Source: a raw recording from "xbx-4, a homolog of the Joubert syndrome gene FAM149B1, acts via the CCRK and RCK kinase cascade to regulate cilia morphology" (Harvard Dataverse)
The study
The authors study XBX-4, the worm homolog of the Joubert syndrome protein FAM149B1, in sensory cilia. They filmed GFP-tagged XBX-4 in amphid, phasmid and AWA cilia of live wild-type and dyf-18 mutant worms to make kymographs and measure particle velocities. DYF-18 is the worm CCRK kinase.

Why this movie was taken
It is one of many recordings in that collection. All were deposited, whether or not the authors used them, so particle movement should not be assumed. It shows the head of a live dyf-18(ok200) mutant, imaged at the cilia of the AWA olfactory neuron. Grey is XBX-4::GFP, expressed from a gpa-4-derived AWA promoter (promoter and tag order inferred from the file name). Dendrites and tissue autofluorescence may also be visible; no structure is labelled. Single plane, one channel (488 nm), 69 frames 0.301 s apart (0 to 20.5 s), 512 x 512 px at 0.133 µm per pixel (about 68 µm wide). No stimulus is recorded; age, immobilisation and orientation are unknown. Light smoothing, fixed contrast with gamma 0.53 (brightest spots may clip), no bleach correction. The stack appears motion-aligned, so shifting black edges, jumps or rotations may be artefacts.

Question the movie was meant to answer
Where is XBX-4::GFP in AWA cilia of a dyf-18 mutant, and do any particles move along them, and if so how fast?

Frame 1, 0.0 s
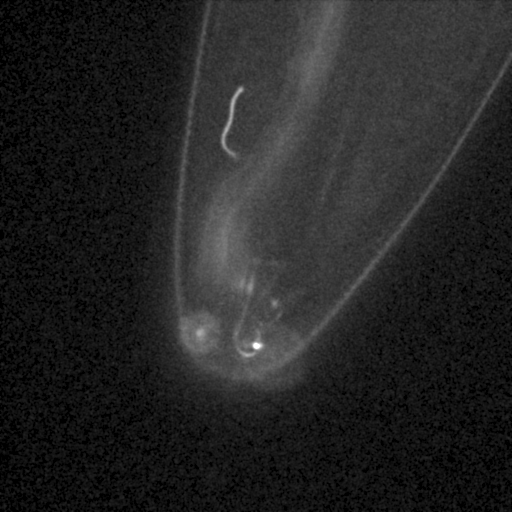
The subject is the AWA olfactory neuron, one of a left-right pair whose dendrite runs to the nose and ends in a cilium that detects volatile odours. Wild-type AWA cilia are elaborately branched. Kinesin-2 motors carry intraflagellar transport (IFT) trains outward from the ciliary base and dynein returns them. DYF-18/CCRK acts upstream of the kinase DYF-5/MAK, and published work indicates that this pathway limits AWA cilium length and promotes branching [PMC9391949]. The recording tests where XBX-4 resides without DYF-18 and whether it travels like IFT cargo.

Here XBX-4::GFP marks a thin process that runs from a pair of brighter patches, presumed here to be the ciliary base region, and hooks back just inside the nose. No side branch leaves its shaft in this plane, which fits the mutant cilium. XBX-4 is faint along the shaft, somewhat stronger in the bend, and concentrated in an intense spot beyond it. That could be a distal accumulation. However, in other AWA recordings from this collection the base and stalk are among the brightest parts, so the spot could instead be the proximal end or stalk seen nearly end-on, with the hook running the opposite way. A nearby spot and short curved fragment may be the partner cilium or another part of the same one. An isolated sinuous segment about 10 µm long lies further back and could be dendrite or misplaced cilium. The broad axial glow is probably pharyngeal autofluorescence. One frame cannot show transport.

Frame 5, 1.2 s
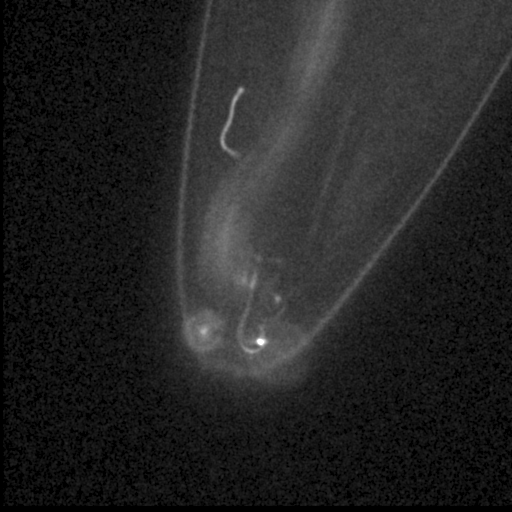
No XBX-4 particle can be followed along the AWA cilium in this first 1.2 s. In wild-type worm cilia, IFT trains typically cover about 0.5 to 1.2 µm/s, so a strong one should already have advanced noticeably. Instead, XBX-4 keeps the same pattern: a faint shaft, a stronger bend and the intense spot. The spot therefore looks like a stable pool over this interval, although faint cargo could be lost in the dim shaft.

The visible movement is of tissue. The cilium and its presumed base come roughly half a micrometre closer to the sinuous segment and swing about as far sideways, and the rounded structure at the nose makes the same sideways swing. A slight head contraction with a small bend probably explains this, and alignment has made the segment look stationary. A faint longitudinal line deeper in the head also becomes clearer, suggesting a small focus change.

One refinement: a faint thread continues past the spot, so XBX-4 may accumulate short of the tip, or another process may overlap there.

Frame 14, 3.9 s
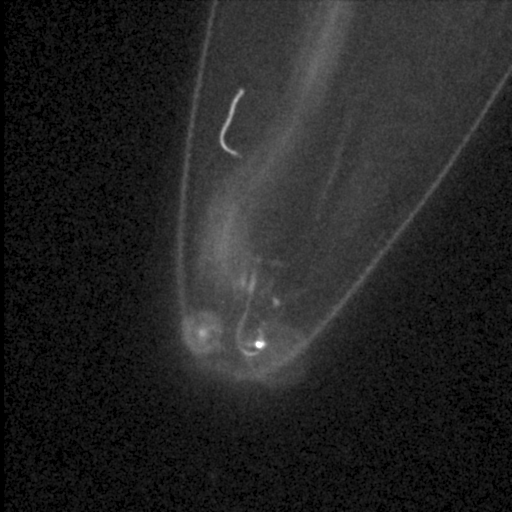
Through 3.9 s, XBX-4 remains in the same places along the AWA cilium, and no particle can be followed in either direction. A train moving at typical wild-type IFT speed would have covered roughly 1.3 to 3 µm in these 2.7 s, yet the intense spot keeps its distance from the presumed base. This strengthens the case for a retained pool, though it does not exclude molecules exchanging within it: spot brightness may be clipped, and weak trains could still be lost in the shaft.

The head has relaxed or tilted back. Cilium and nose shift about 0.4 µm away from the sinuous segment, mostly between 2.1 and 3.0 s, roughly undoing the earlier approach. The curved fragment fades while two streaks at the presumed base separate more clearly, probably a small tilt or focus change rather than XBX-4 redistribution. A faint strand inside the bend now leads to the spot, so some of its brightness could come from overlapping processes.

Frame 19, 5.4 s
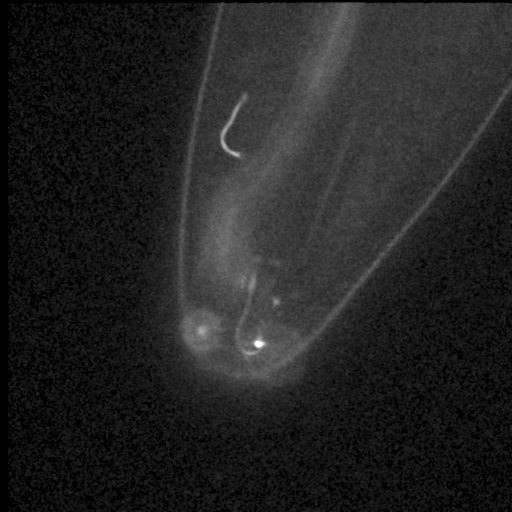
The AWA cilium still carries no XBX-4 particle that can be followed. A typical wild-type train would have covered about 0.7 to 1.8 µm in these 1.5 s, but the intense spot and the stronger bend keep their places relative to the presumed base. The spot therefore continues to behave as a retained pool in this dyf-18 mutant, although weak cargo could still be missed.

What changes is the tissue behind the nose. The head bends slightly: the cuticle on both sides and the pharynx swing the same way by roughly 0.3 to 0.9 µm, most at the rear, while the nose and cilium hardly move. The isolated sinuous segment also bends: its rear end comes roughly 0.7 µm closer to the nose and blurs, while its forward hook sharpens. This process is probably being passively compressed and tilted by a small muscle-driven head movement, so its apparent shortening is not evidence of disassembly. Its near-uniform XBX-4 signal likewise shows no separable moving particle.

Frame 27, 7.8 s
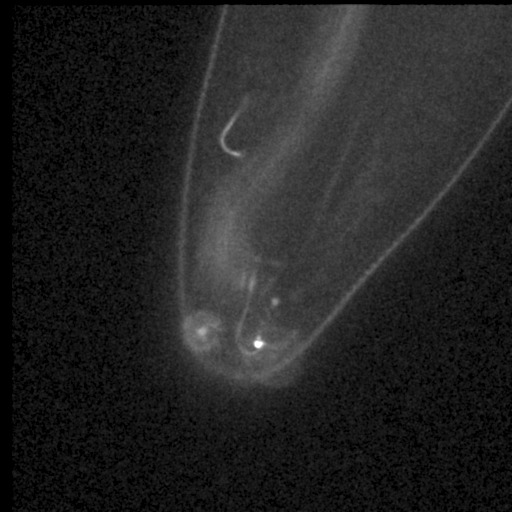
The AWA cilium keeps its XBX-4 in place while the head slowly bends and rolls around it. The pharynx and the body wall on the spot's side drift up to about 1 µm to the same side, most of it before 6.6 s, whereas the opposite wall shifts only about a quarter of that and the nose hardly moves. This uneven shift fits a roll or tilt added to simple bending.

The tilt brings different cilium parts into focus. The stronger bend loses over a third of its signal, while a faint arc running from the intense spot toward the cuticle appears gradually over the same seconds, along with fine strands near the presumed base. The sinuous segment's rear end dims further while its hook keeps its place. Slight bleaching may contribute, but these opposite changes argue against XBX-4 leaving the bend or segment.

The spot stays the same distance from the base, although a typical wild-type train would have covered roughly 1.2 to 2.9 µm. No particle can be followed. The retained pool remains plausible, but the adjoining arc and strands make overlapping processes, a fork, or a piece of cilium seen end-on stronger alternatives to distal accumulation.

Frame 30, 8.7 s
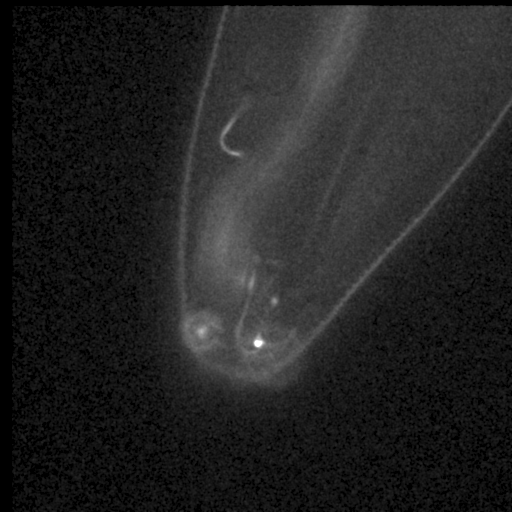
The AWA cilium again shows no XBX-4 particle that can be followed. A typical wild-type train would have covered about 0.5 to 1.1 µm in these 0.9 s, yet the intense spot keeps its distance from the presumed base. The interval adds little by itself, but it extends the run without detectable transport.

The head has almost settled: nose, pharynx and body wall move by only about a tenth of a micrometre. The bend reaches its faintest near 8.4 s, just as the arc from the spot toward the cuticle is at its clearest so far, and the bend then begins to recover while the arc weakens slightly. The sinuous segment dims a little further. These opposite changes again suggest tilt or focus rather than XBX-4 moving along the cilium. The arc, if it is ciliary, could mean that the process continues or forks at the spot, or that another crosses it.

The rounded structure at the nose, with its central spot, is probably the mouth or a lip sensillum and stays unchanged.

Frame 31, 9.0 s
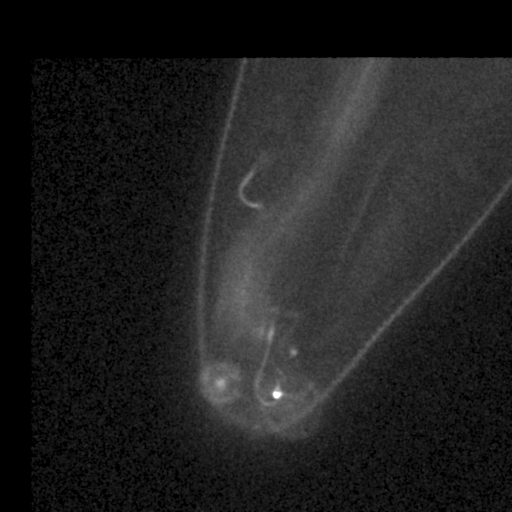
The AWA neuron and the nose around it stay almost still over this single frame interval. The apparent jump of about 7 µm is an alignment artefact, because cilium, pharynx, cuticle and image border all shift together by the same amount. The intense spot keeps its distance from both the presumed base and the smaller neighbouring spot. A wild-type train would cover only about 0.15 to 0.36 µm in 0.3 s, so this interval alone says little about transport.

A small focus or tilt change is still visible. The bend is sharper and can be followed almost to the intense spot, and a faint strand rises clearly from the spot's far side, while the sinuous segment softens and the arc toward the cuticle fades. The bend's return fits the earlier view that XBX-4 had not left it. It also makes the spot look more probably connected to this cilium, either as an accumulation along it or a crossing with the adjoining strand.

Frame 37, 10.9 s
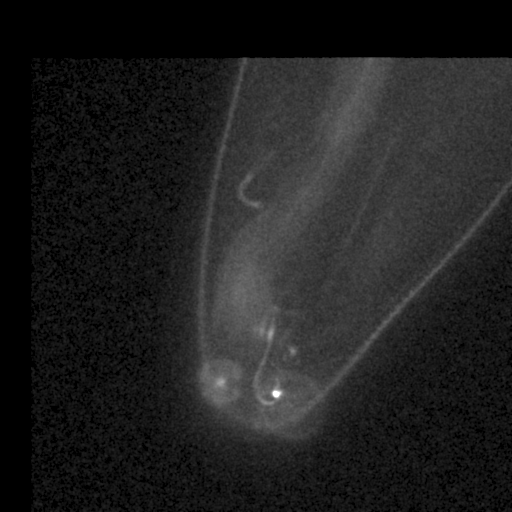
The AWA cilium again shows no XBX-4 particle that can be followed, even though a typical wild-type train would cover about 0.9 to 2.2 µm in these 1.8 s. The intense spot keeps its place relative to the presumed base and remains joined to the bend, which favours a stable pool or a fixed crossing of processes over moving cargo. Slow exchange within the spot, or weak trains in the dim shaft, would still escape detection.

The head probably tilts slightly while the nose stays almost still, so the focal plane moves back onto the hook. The bend brightens by about half and the presumed base sharpens, whereas the arc toward the cuticle fades almost to nothing and the deep longitudinal line weakens. The isolated segment also dims, and only its blurred hook remains easy to see. Bend and arc thus trade places in both directions, the bend fading as the arc appears and returning as it goes. That is expected of two parts lying at different depths, and it argues against XBX-4 having drained from the bend or the segment having begun to disassemble.

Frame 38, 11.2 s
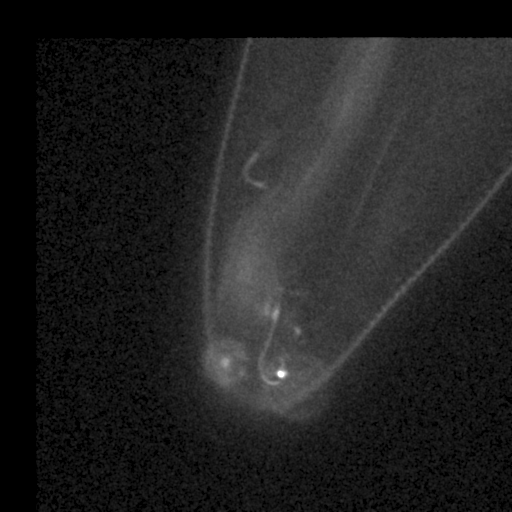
The AWA cilium and its XBX-4 pool stay essentially where they were over this single frame interval. The jump of roughly 2.7 µm is another alignment artefact, because the intense spot, presumed base, sinuous segment, nose and image border all move together. A wild-type train would cover only about 0.15 to 0.36 µm in 0.3 s, so the absence of visible transport here adds almost nothing.

Bend, presumed base and sinuous segment keep nearly the same brightness, and the arc toward the cuticle remains hardly visible, so the focal plane has barely changed. The strand on the spot's far side now curves back toward the shaft instead of appearing straight. If it belongs to this cilium, the process probably curls onward past the spot, which would place the XBX-4 concentration short of the tip. A second process crossing there, or a fine branch, remains possible.

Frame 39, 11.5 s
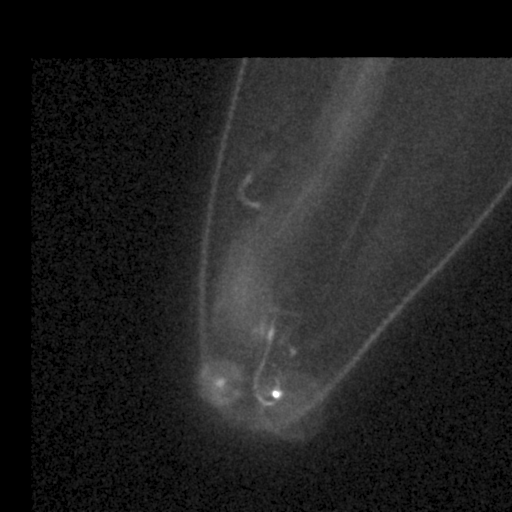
The AWA cilium and its XBX-4 stay essentially in place over this single frame interval. The jump of about 2.7 µm is again an alignment artefact, since cilium, sinuous segment, nose and image border all shift together. The intense spot remains about 8 µm from the brighter base streak. A wild-type train would cover only 0.15 to 0.36 µm in 0.3 s, so this interval barely tests transport.

The strand on the spot's far side still rises and curves back toward the shaft. Its persistence modestly supports a real process there, either this cilium curling onward or another crossing it, rather than noise in one frame.

Near the presumed base, the second streak blurs while a fine strand running sideways and a short thread beside the smaller neighbouring spot become clearer. These faint differences probably reflect a slight focus change, not XBX-4 redistribution. The thread hints that the neighbouring spot belongs to a thin process, possibly the partner cilium.

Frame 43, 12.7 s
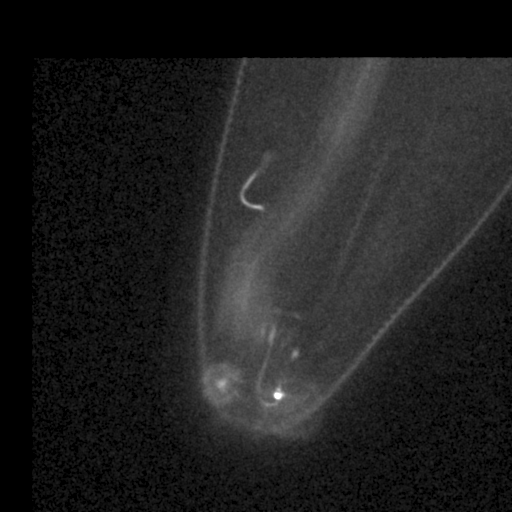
The head is probably tilting slightly in depth, bringing the isolated sinuous segment into focus while the AWA cilium's shaft and bend soften. The segment brightens steadily along its whole hook, with no bright point running along it, and its rear end reappears as a diffuse knob. Such an even gain is hard to explain by XBX-4 arriving as transported particles, and it confirms that the earlier dimming was neither lasting loss of XBX-4 nor disassembly.

In the cilium, the bend draws a few tenths of a micrometre closer to the intense spot, as a tilted hook would in projection. The strand on the spot's far side fades to a short stub, so its route beyond the spot remains unresolved. The smaller neighbouring spot becomes more compact and clearer.

The intense spot stays about 8 µm from the presumed base, although a typical wild-type train would cover 0.6 to 1.4 µm in these 1.2 s. No particle can be followed, so a retained pool or fixed overlap still fits best.

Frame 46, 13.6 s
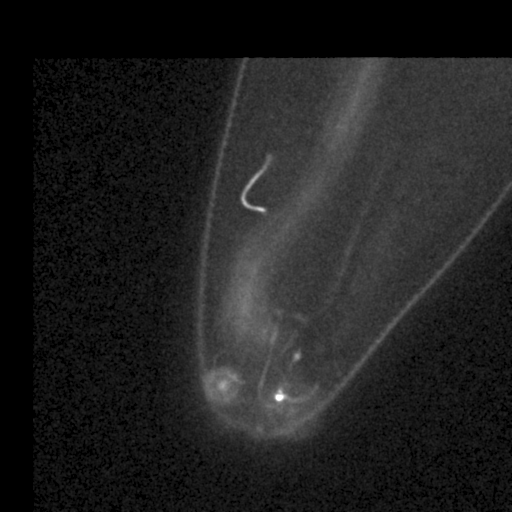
The focal plane is sampling a different depth of the AWA endings, probably because the head keeps tilting slightly. The bend and presumed base streaks fade while the arc running from the intense spot toward the cuticle sharpens over about 5 µm. XBX-4 transport is an unlikely cause: the arc emerges within about 0.6 s, which would require several times typical IFT speed, and no bright point moves along it.

With arc and bend meeting at the spot in alternation, one process may pass through it in depth, or two may cross there. This makes the spot a weaker case for accumulation at a ciliary tip.

The deep longitudinal line now curves toward the fine strands behind the smaller neighbouring spot. It is possibly a dendrite, perhaps the partner AWA's, which would suit a second cilium there.

The sinuous segment has regained its full length of about 10 µm, consistent with refocusing. The spot still lies about 8 µm from the presumed base, and no particle can be followed.

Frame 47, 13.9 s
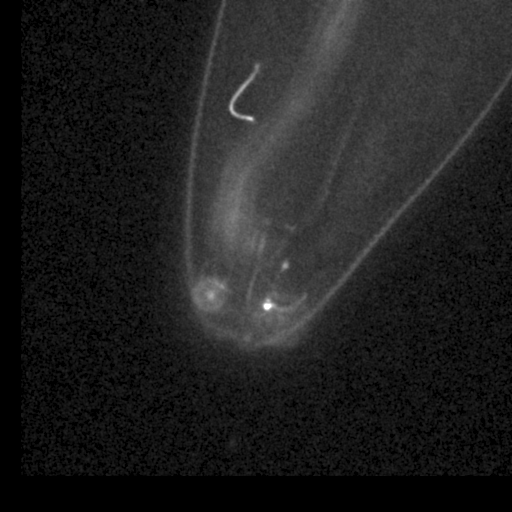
The AWA cilium and its XBX-4 stay essentially in place over this single frame interval. The jump of about 12 µm is another alignment artefact, because the intense spot, sinuous segment, nose and image border all move together. A wild-type train would cover only 0.15 to 0.36 µm in 0.3 s, so seeing no transport here adds little.

The arc toward the cuticle persists with the same 5 µm reach and no bright point along it. If it is ciliary, this supports a fixed process brought into focus rather than one extending or being filled by arriving cargo. The bend stays faint, so whether shaft and arc are continuous through the spot remains open.

A second streak reappears beside the presumed base while the fine strands behind the smaller neighbouring spot fade, probably another slight focus change. The deep longitudinal line also fades before reaching those strands, so its suggested link to a partner cilium remains unconfirmed.

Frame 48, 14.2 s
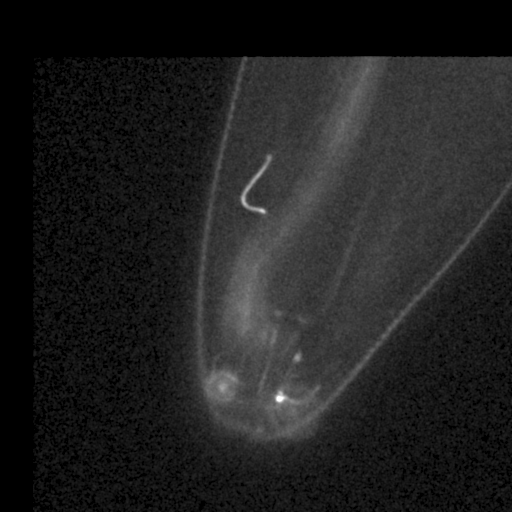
The AWA cilium and its XBX-4 stay essentially in place over this single frame interval. The jump of about 12 µm is another alignment artefact, because the intense spot, smaller neighbouring spot, sinuous segment, nose and image border all move by the same amount. A wild-type train would cover only 0.15 to 0.36 µm in 0.3 s, so this step barely tests transport.

The arc toward the cuticle keeps its reach and curvature. Its middle looks slightly fainter relative to its two ends, but a one-frame difference this small is more likely focus or noise than XBX-4 moving along it. Near the presumed base, a faint patch and fine strands become a little clearer, probably for the same reason.

A faint thread leaves the smaller neighbouring spot toward the intense spot. If real, it could be a second process, possibly the partner cilium, converging there, which would modestly favour overlap over accumulation at a single tip. The gap before the intense spot leaves this unproven.

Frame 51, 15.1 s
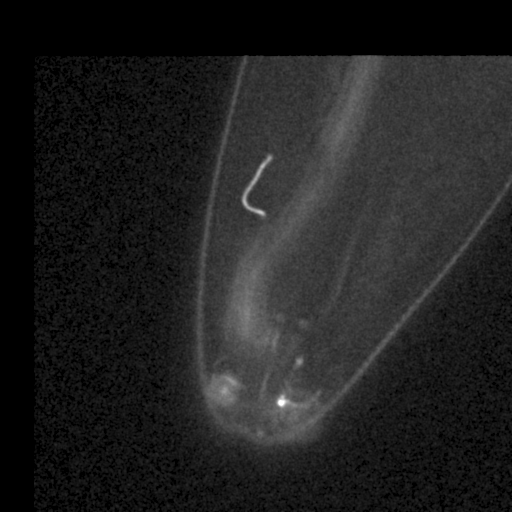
The worm's head extends or tilts slightly, carrying the AWA endings with it. The intense spot, presumed base, smaller neighbouring spot and nose tip all move about half a micrometre away from the rear end of the sinuous segment, whose hook opens a little as if passively stretched. Further back, the pharynx and both sides of the body wall swing together by up to about half a micrometre relative to the nose, so muscle-driven movement is likelier than a change in the cilium.

XBX-4 stays put within that moving tissue. The two spots remain about 6 µm apart and no particle can be followed, whereas a typical wild-type train would cover roughly 0.5 to 1.1 µm. The shaft fades in its middle as the deep longitudinal line curves again toward the strands behind the smaller spot, probably a focus exchange.

The thread from the smaller spot now reaches almost to the intense spot, nearly closing the earlier gap. This strengthens the case that a second process, perhaps the partner cilium, converges there. A proximal stretch of the same cilium leading to the spot is another possibility, and continuity remains unproven.

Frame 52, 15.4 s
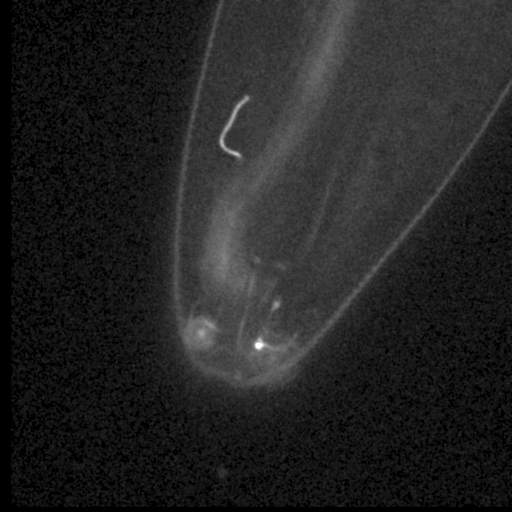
The AWA cilium's shaft returns to focus over this single frame interval, while the XBX-4 pool stays in place. The jump of about 8 µm is another alignment artefact, because cilium, sinuous segment, nose and image border all move together.

At 15.1 s the shaft was broken in its middle for roughly 3 µm; now XBX-4 marks it almost continuously from the presumed base toward the bend. Filling that gap by transport would need about 10 µm/s, roughly ten times typical IFT speed, so a small tilt or focus change is much likelier. This supports the earlier reading that XBX-4 had not left the shaft. The deep longitudinal line loses its curved end at the same time, as expected if it lies at a different depth.

The two spots remain about 6 µm apart, and the thread between them persists, modestly favouring a real second process. The arc is also retained, with no bright point along it. One step of 0.3 s barely tests transport.

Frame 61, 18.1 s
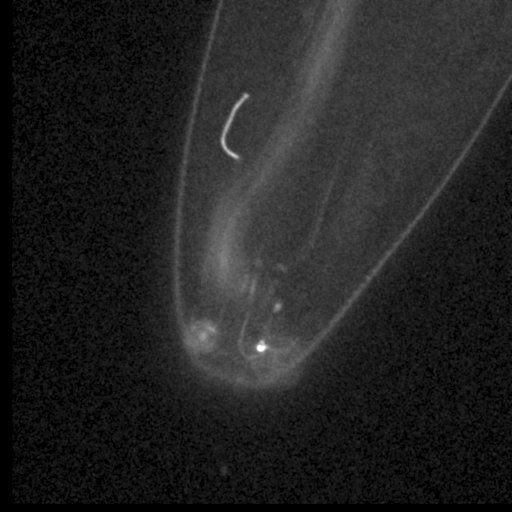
The AWA cilium's bend comes back into focus as the head tilts slowly, while its XBX-4 pool stays put. The bend returns gradually, faint by 16.3 s and recognisable by 16.9 s, and now curves almost to the intense spot, as the arc toward the cuticle loses over a third of its signal. A short gap shows in the upper shaft at the end of the interval. No bright point enters the bend, and this repeats the earlier exchange between bend and arc, so two depths coming in and out of focus explain it better than XBX-4 delivery. The partly recovered bend also shows that XBX-4 was retained there.

The pharynx and body wall swing sideways by about half a micrometre relative to the nose. Over the same interval the sinuous segment smooths from a kinked shape into a simple hook, probably flexed passively by the surrounding tissue; its signal stays nearly even along its length.

The two spots remain almost 6 µm apart, although a typical wild-type train would cover about 1.3 to 3.2 µm in these 2.7 s. No particle can be followed, but weak trains could still be missed.

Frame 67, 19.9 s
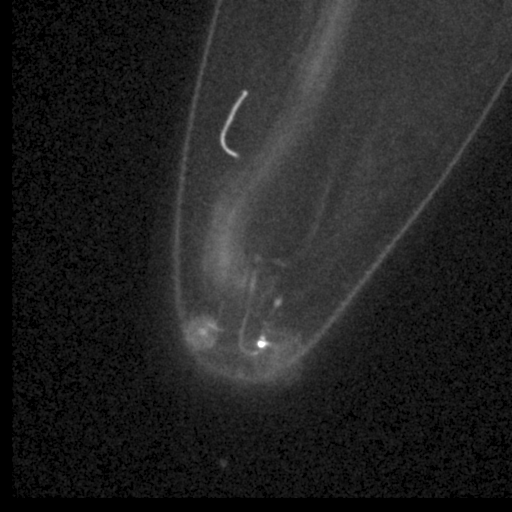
The whole AWA hook now lies close to the focal plane, probably after another slight tilt, and XBX-4 marks it almost continuously. From the presumed base, down the shaft and around the bend to the intense spot, the visible path is about 12 µm. The upper shaft, faint at 18.1 s, is clear again, while the arc toward the cuticle shrinks to a short stub beside the spot. No bright point runs along the shaft as it returns, so refocusing explains this better than delivery of XBX-4.

The unbroken path strengthens the case that the spot belongs to this cilium. It does not show that the cilium ends there, because the stub and the small point beside the spot could be its continuation or a crossing process. The thread toward the smaller spot varies between frames, so convergence of a partner cilium remains unproven.

The two spots stay nearly 6 µm apart, although a typical wild-type train would cover about 0.9 to 2.2 µm. No particle can be followed.

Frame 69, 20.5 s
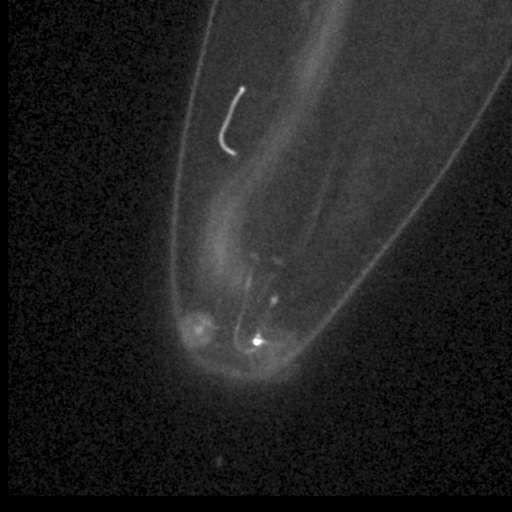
The AWA cilium ends the recording with its XBX-4 in place. Over these 0.6 s the hook, intense spot and nose shift by nearly the same amount as the image border, so most of the displacement is alignment. The two spots stay about 6 µm apart and no particle can be followed, although a wild-type train would cover only about 0.3 to 0.7 µm. The bend softens a little. The deep longitudinal line stays faintly visible, heading toward the strands near the presumed base, which fits a dendrite approaching a ciliary base without proving continuity.

Over 20.5 s, a strong train at typical wild-type speed could have traversed most or all of the visible 12 µm path. Repeated trains adding even a quarter to the shaft's brightness should have drawn visible diagonal tracks, and none appear. XBX-4 here instead behaves as a dim, persistent shaft signal plus a retained pool or fixed overlap. Weaker trains, molecular exchange, or movement in parts out of focus could escape detection. In wild-type AWA, IFT is itself seen in the short primary stalk and only very rarely in the thin branches [PMC11593760], so quiet distal cilium need not reflect the mutation, and this movie alone cannot assign the pattern to loss of DYF-18.

